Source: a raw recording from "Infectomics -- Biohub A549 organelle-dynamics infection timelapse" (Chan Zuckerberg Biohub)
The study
The archive films live A549 human lung adenocarcinoma cells carrying fluorescent reporters, with or without flavivirus, on Mantis, a combined label-free and light-sheet microscope. With this marker there are 30 fields labelled dengue virus, MOI 5, and 6 uninfected fields. Some labels are uncertain: well D2 may be an uninfected control, and row C, which holds the controls, looks unlike row D and may have had an unrecorded treatment.

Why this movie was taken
It is one field of well D4, labelled dengue virus, MOI 5, in a collection on organelle dynamics during infection; it was not chosen for what it shows. Left: fluorescence, green = SEC61B (endoplasmic reticulum), magenta = pAL40 (viral infection reporter). From general knowledge, not the record, such sensors are anchored in the ER and move into the nucleus once the viral protease cuts them. Right: label-free phase of the same field, one plane. 67 frames, 30 min apart, 3 to 36 h after infection (taking the archive's time as the first frame); 0.227 µm per pixel. Fluorescence is a projection that may miss part of the cells' depth, shown with gamma 0.7 and fixed contrast; bright parts can saturate. Bleaching, drift and focus are uncorrected.

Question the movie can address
Do the ER marker, the reporter's brightness and location, and the cells' shape, number and behaviour change over time, and if so when and in which cells?

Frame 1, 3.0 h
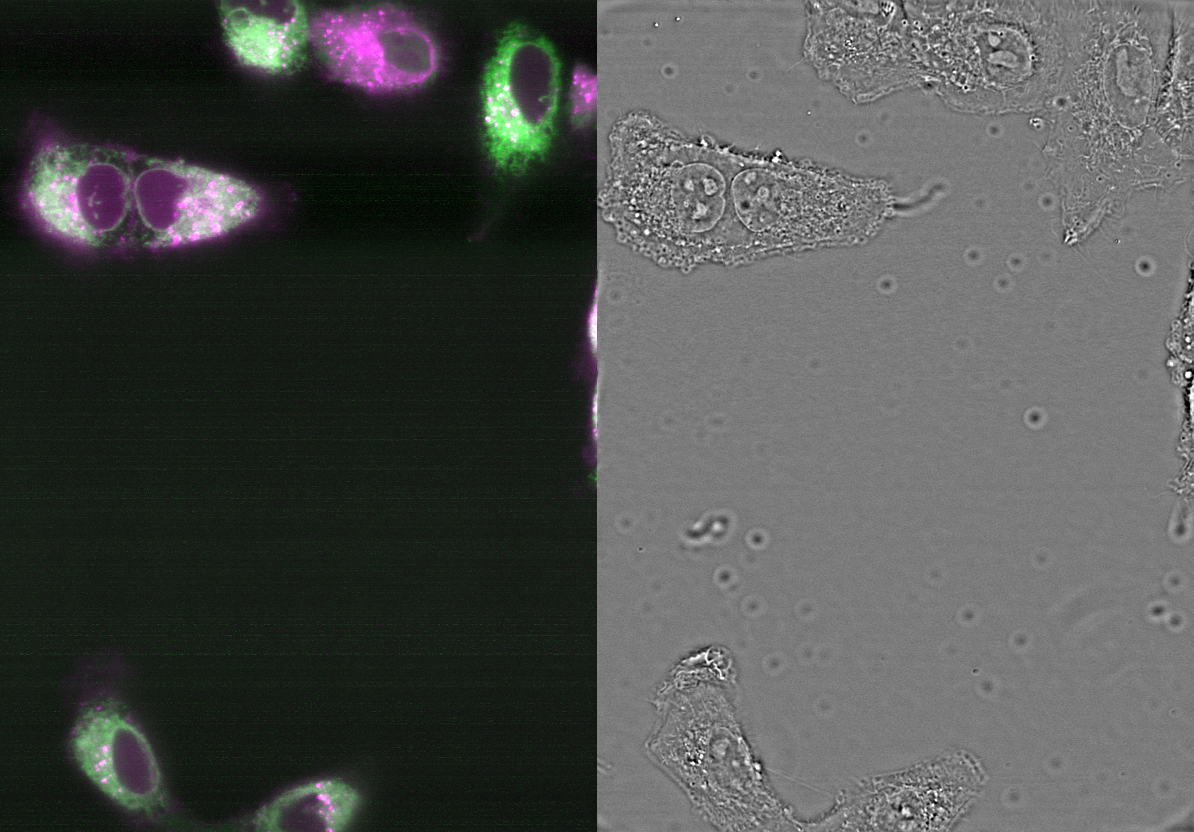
These A549 lung adenocarcinoma cells are sparse, flat and attached, and each carries two reporters. SEC61B, a subunit of the ER translocon, shows the ER sheets and tubules and the nuclear envelope continuous with them. pAL40 reports infection: sensors of this kind are held on the ER until the viral protease cuts them, and the freed fragment then enters the nucleus [PMC9640912]. Dengue enters by endocytosis, translates its polyprotein at the ER and remodels ER membrane into replication sites, so the movie can test whether ER form, reporter location and cell survival change together.

At 3 h, the cells look largely pre-response. SEC61B outlines smooth nuclear rims and fills the perinuclear cytoplasm, and thin lines inside some nuclei are probably envelope infoldings. pAL40 lies mostly in the cytoplasm, partly in bright puncta that could be lysosomes or reporter aggregates. The nuclei hold less than half the signal of the cytoplasm beside them, as they also do in uninfected fields, so this dim nuclear signal does not show infection.

Expression differs from cell to cell: one upper cell is rich in pAL40 and poor in SEC61B, while its neighbour is the reverse. Each cell must therefore be compared with itself. The large body at the left has two closely apposed nuclei with clear nucleoli inside one outline, so it is either one binucleate cell or two tightly joined cells, perhaps daughters of a recent division.

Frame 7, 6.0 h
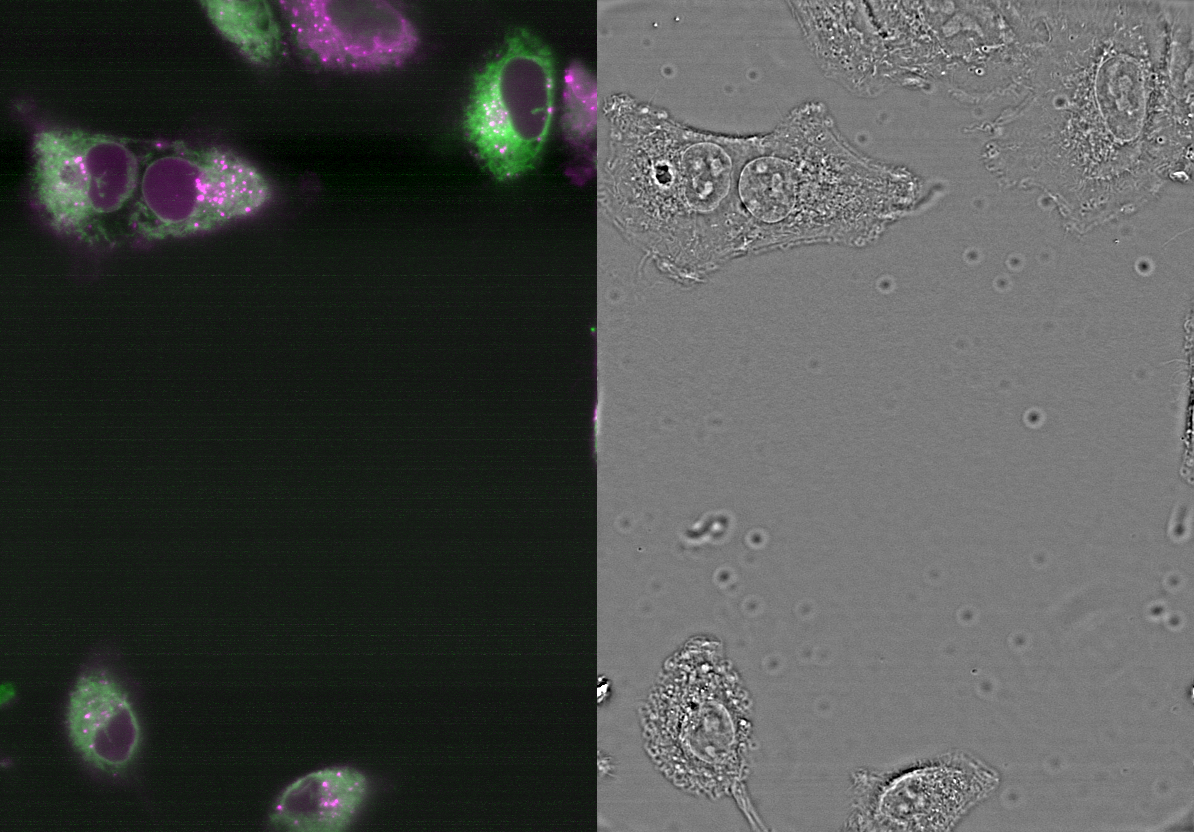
The cells are still mainly crawling and reshaping, and none shows clear reporter activation. In the paired-nucleus body, the nuclei separate, meet again and part within one continuous outline, which a binucleate cell or two tightly joined cells could both do. Its diffuse cytoplasmic SEC61B and pAL40 both fade, leaving pAL40 puncta more distinct beside the right nucleus. Nuclear pAL40 does not rise, and uninfected fields dim in both markers over the same hours, so bleaching and cell spreading explain most of this better than cleavage.

Near the left nucleus, small phase-dark bodies appear around 4.5 h, and one larger body is evident by 6 h, beside a small gap in the ER. Nucleoli, which are dense, look bright in this phase image, so a dark body is probably a fluid-filled endolysosome or vacuole, not specifically a dengue replication site.

The lower neighbours lose their thin connection around 5 h; the left one then shortens, keeping a narrow tail, while the SEC61B-rich upper cell replaces its long tail with a broad lamella. Such remodelling is ordinary motility in A549 cells.

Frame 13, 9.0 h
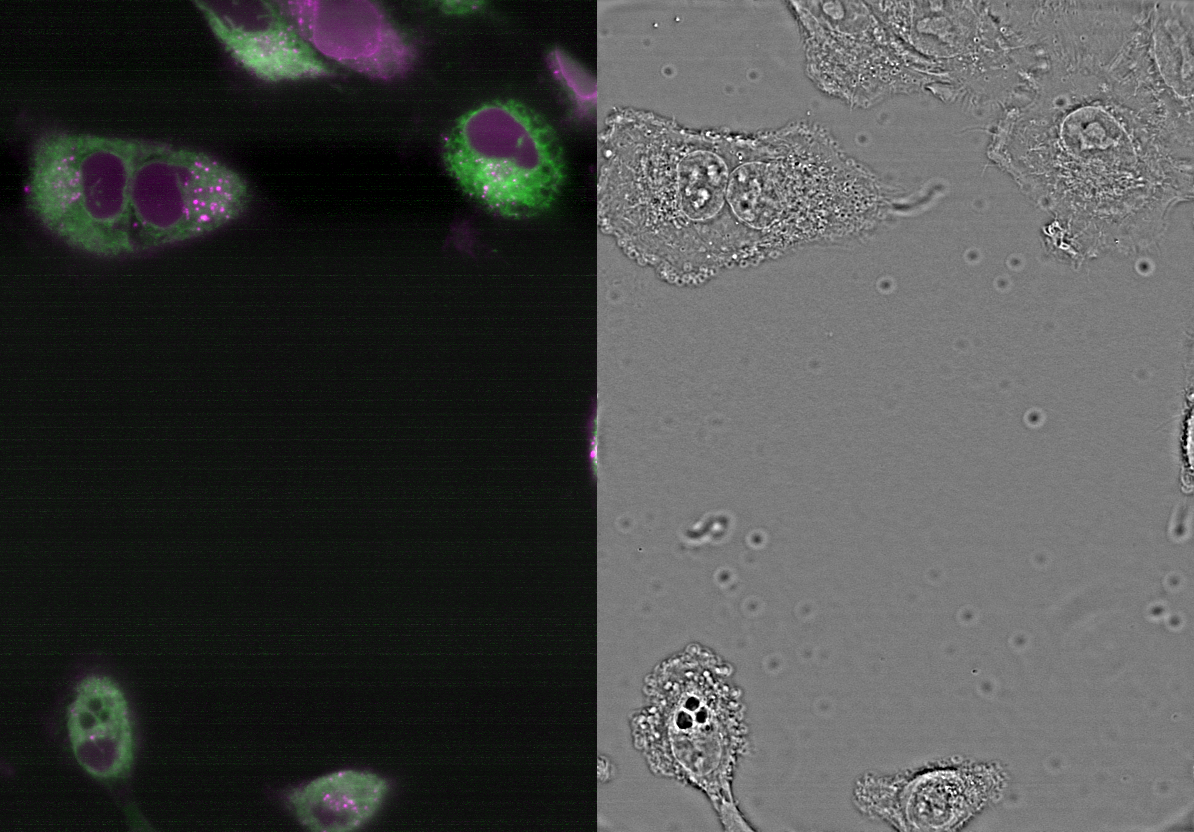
Two upper cells now give the first signs of reporter activation. In the SEC61B-rich cell, nuclear pAL40 climbs from about 7.5 h and by 9 h is roughly 1.7 times its 6 h level, exceeding the cytoplasm beside it, where it was only half as bright at 6 h. In the pAL40-rich cell, the nucleus was dimmer than the surrounding cytoplasm at 6 h, but by 9 h it is at least as bright. Protease-freed reporter entering the nucleus would do both; the pAL40-rich cell is cut off by the field edge and has shifted, so its signal must persist to count. A published ER-anchored dengue sensor begins to enter nuclei at about 8 h [PMC9640912], close to this timing.

The lower-left cell is building vacuoles. They appear beside its nucleus at 6.5 h and become three rounded compartments by 8.5 h, excluding SEC61B and holding no evident pAL40. They look dark in phase, which suggests fluid contents, so they are probably swollen endosomes, lysosomes or macropinosomes; infection is not needed to explain them.

The single vacuole in the paired-nucleus body is gone by 7 h, and its two nuclei stay apposed within one outline. Its cytoplasmic pAL40 keeps fading until it is about level with the nuclei, although the nuclei themselves do not brighten.

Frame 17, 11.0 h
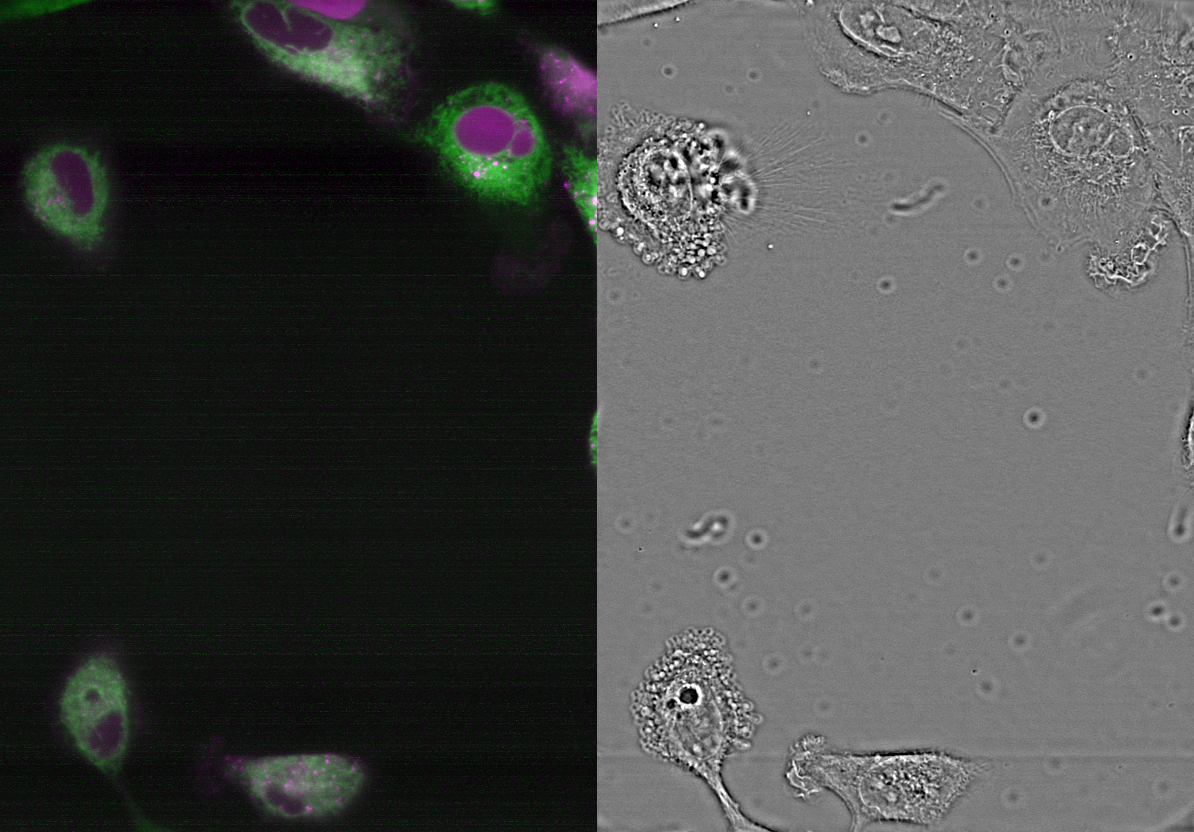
The SEC61B-rich upper cell now gives the clearest sign of reporter activation. Its nuclear pAL40 keeps rising from 9 to 10.5 h and stays high at 11 h while SEC61B stays strong and its ER network intact, as expected if viral protease is freeing the reporter. Its nucleus also pinches along an SEC61B-lined fold, leaving a small lobe by 10.5 h; the cause is unknown. The pAL40-rich cell keeps its bright nucleus, while the nucleus of the cell beside it stays dim, so the response differs between neighbours.

The paired-nucleus body proves to be two apposed cells with different fates. The right one withdraws its leading edge from about 9.5 h, leaving retraction fibres, and by 11 h has rounded into refractile blobs lifted out of the imaged depth, so both fluorescent signals vanish; the left one keeps its nucleus and ER. The right cell is probably dying, though rounding for mitosis is possible. Its nuclear pAL40 did not rise beforehand, but its cytoplasmic pAL40 had faded to about the nuclear level, which uninfected cells do not show, so early reporter cleavage cannot be excluded.

The lower-left cell's three vacuoles reduce to mainly one, by fusion or shrinkage.

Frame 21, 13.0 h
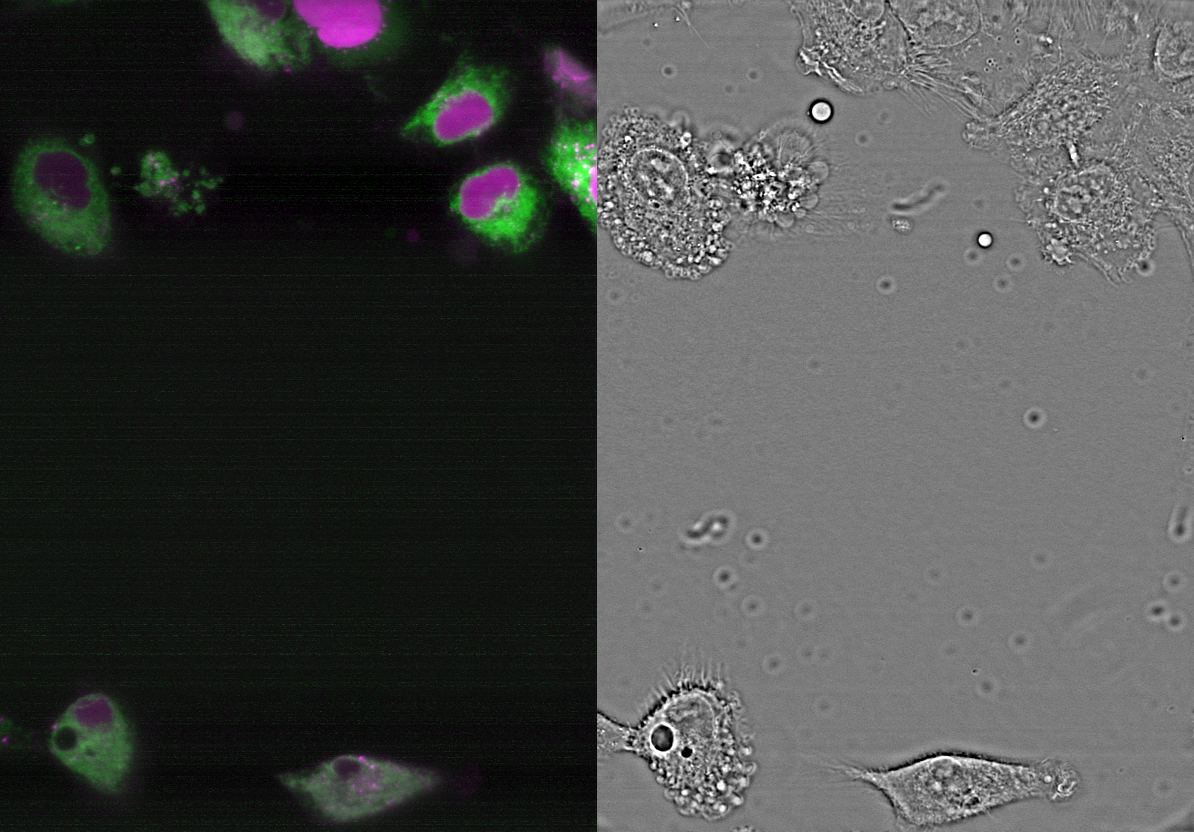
The SEC61B-rich upper cell divides, showing that a cell with nuclear pAL40 can still cycle. At 12 h it has one nuclear outline without the small lobe. By 12.5 h it is round and refractile, with chromosomes gathered centrally, coarse ER pushed to the periphery, and pAL40 dispersed as the nuclear envelope opens. By 13 h two daughters have re-formed nuclei and spread, joined by a short phase-bright rod, probably the midbody. Both nuclei refill with pAL40 within 30 minutes, as expected of a soluble, imported fragment, though this does not prove viral protease cut it.

The pAL40-rich cell's nucleus is now brilliant and clearly in view, strengthening the case for activation there. The surviving left cell's nucleus stays dim, but its cytoplasmic pAL40 keeps draining away while SEC61B holds, so the nucleus is no longer the darker compartment.

That cell's partner did not round for mitosis: it shrinks into clumps with fragmented SEC61B and scattered pAL40 puncta, then swells into pale blebs by 13 h, confirming death, perhaps apoptotic. The lower-left cell blebs and turns as its main vacuole enlarges again after 12 h.

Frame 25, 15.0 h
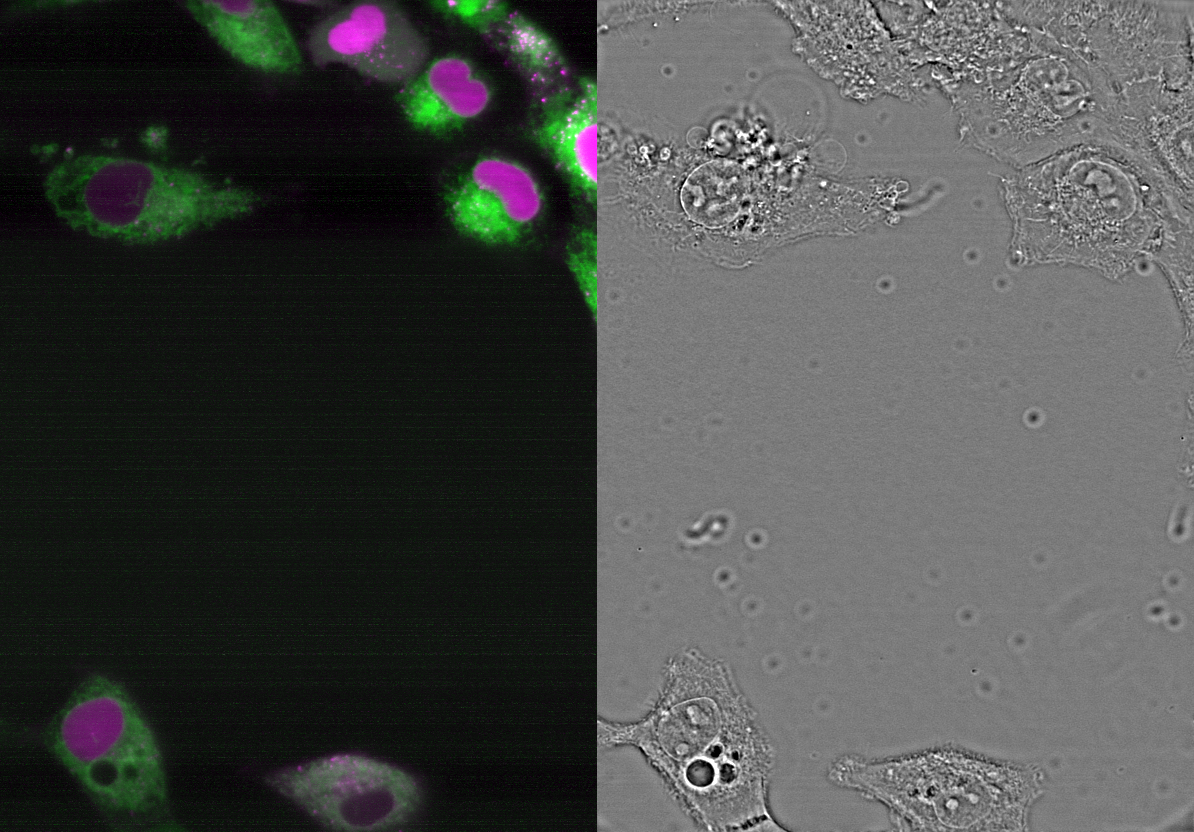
Reporter activation is spreading to more cells but is not synchronous. In the vacuolated lower-left cell, nuclear pAL40 climbs steadily from 13 to 15 h and now clearly exceeds the cytoplasm, which fits protease-freed reporter accumulating while the SEC61B network and vacuoles persist. The lower-right cell keeps the early pattern, with a nucleus about half as bright as its cytoplasm. The surviving left cell is in between: its nucleus is still dim in absolute terms, but its cytoplasm has lost most of its pAL40 while keeping SEC61B, so the nucleus now exceeds it. Weak cleavage with little new reporter being made would do this; the cell elongates and crawls beneath or beside its dead neighbour's debris.

The two daughters retain strong nuclear pAL40. Their midbody rod is no longer evident from about 14 h, suggesting abscission, and each nucleus bends into a kidney shape around compact SEC61B-rich ER. Dengue can concentrate ER beside the nucleus, but post-mitotic reorganisation around the centrosome and Golgi would look similar.

The pAL40-rich cell probably divides too: at 14.5 h it is rounded, with its pAL40 diluted, and by 15 h a flat cell with a smaller bright nucleus and residual cytoplasmic pAL40 lies there. No sister is identifiable, so division is inferred.

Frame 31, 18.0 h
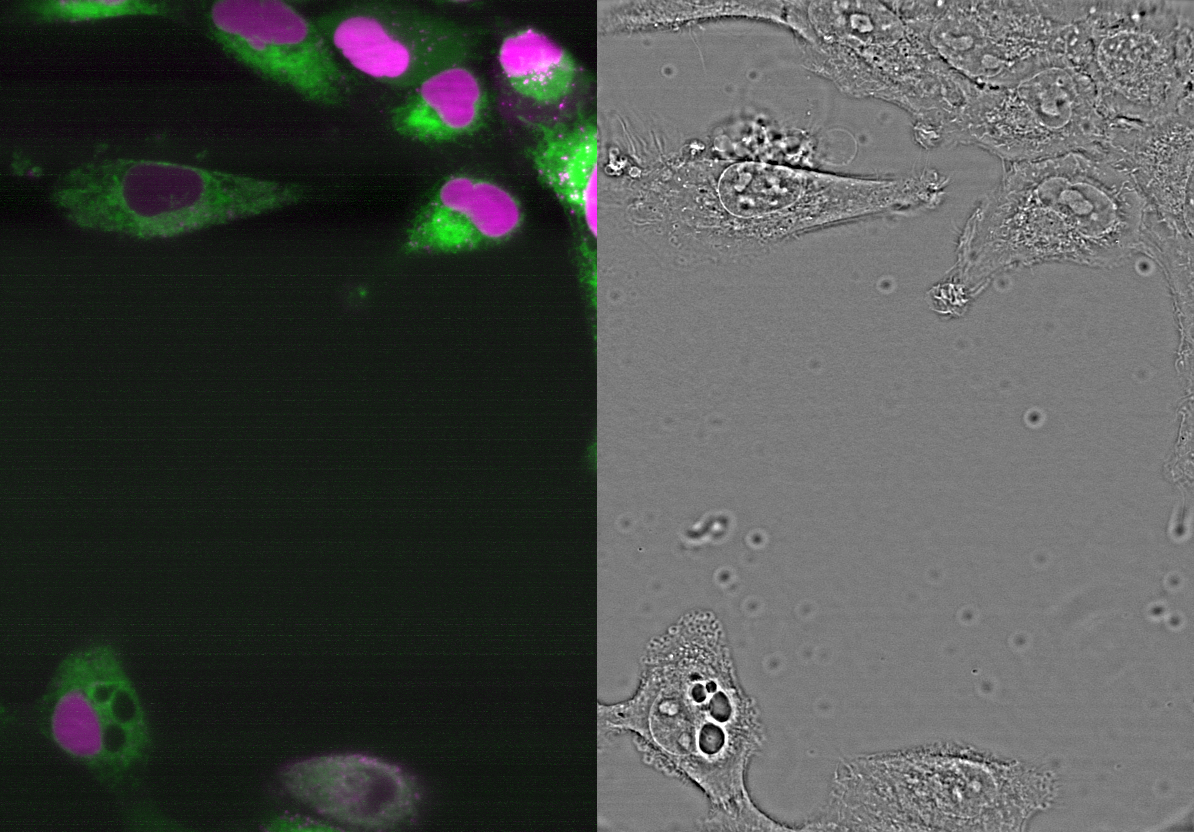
Reporter activation is holding in the upper cluster and reaching another cell there. As that cell crawls into view, its nucleus becomes clearly pAL40-rich. The surviving left cell shows only the weak version, a nucleus still dim but brighter than its nearly emptied cytoplasm, whereas the lower-right cell keeps a nucleus about half as bright as its cytoplasm. The post-mitotic pAL40-rich cell loses its residual cytoplasmic pAL40 by 15.5 h while its nucleus stays bright, as expected if freed reporter finishes nuclear import after division.

At the upper right, a puncta-rich cell contracts at 17.5 h with a refractile border and pAL40 spread through it, then has a bright nucleus and is flat again by 18 h. This could be rapid mitotic exit, but no sister is identifiable.

The lower daughter's nucleus pinches into two lobes, rounds out and indents again around its compact ER, so the deformation is reversible, probably mechanical. From 17.5 h it extends a thin process carrying SEC61B to its ruffled tip.

The activated lower-left cell survives; its largest vacuole shrinks while others enlarge, suggesting continued endolysosomal exchange or fluid shifts.

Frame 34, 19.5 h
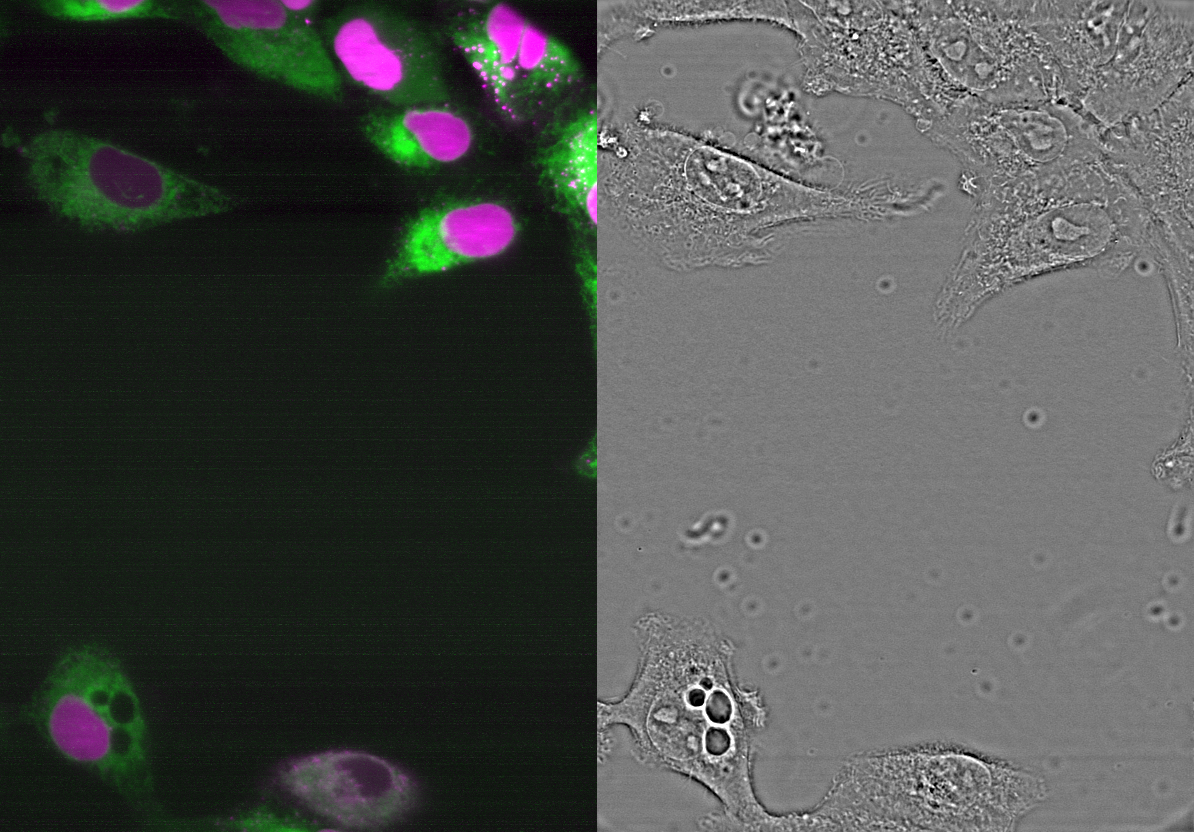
Reporter activation holds its uneven pattern. The two daughters and the lower-left cell keep pAL40-rich nuclei. The lower-right cell still carries about twice as much pAL40 in its cytoplasm as in its nucleus, which fits largely uncut reporter. The surviving left cell has a nucleus far dimmer than the activated ones, yet its cytoplasm is now so poor in pAL40 that the nucleus outshines it, so a small cut pool is likely there. That cell broadens its lamella and separates from its dead neighbour's debris.

The lower daughter's nucleus loses its indentation over 18.5–19.5 h and becomes a smooth oval, while its SEC61B-rich ER draws out toward the leading process. That process shortens, re-extends and becomes a tapered protrusion. This again suggests reversible mechanical deformation during migration rather than progressive nuclear damage.

The puncta-rich upper-right cell is seen with a divided nuclear pAL40 signal at 19–19.5 h, amid abundant cytoplasmic puncta. Two closely packed nuclei, deep envelope folds or abnormal mitotic exit could explain it; the cell's shift at the field edge prevents a choice. The puncta are probably lysosomal or aggregated reporter.

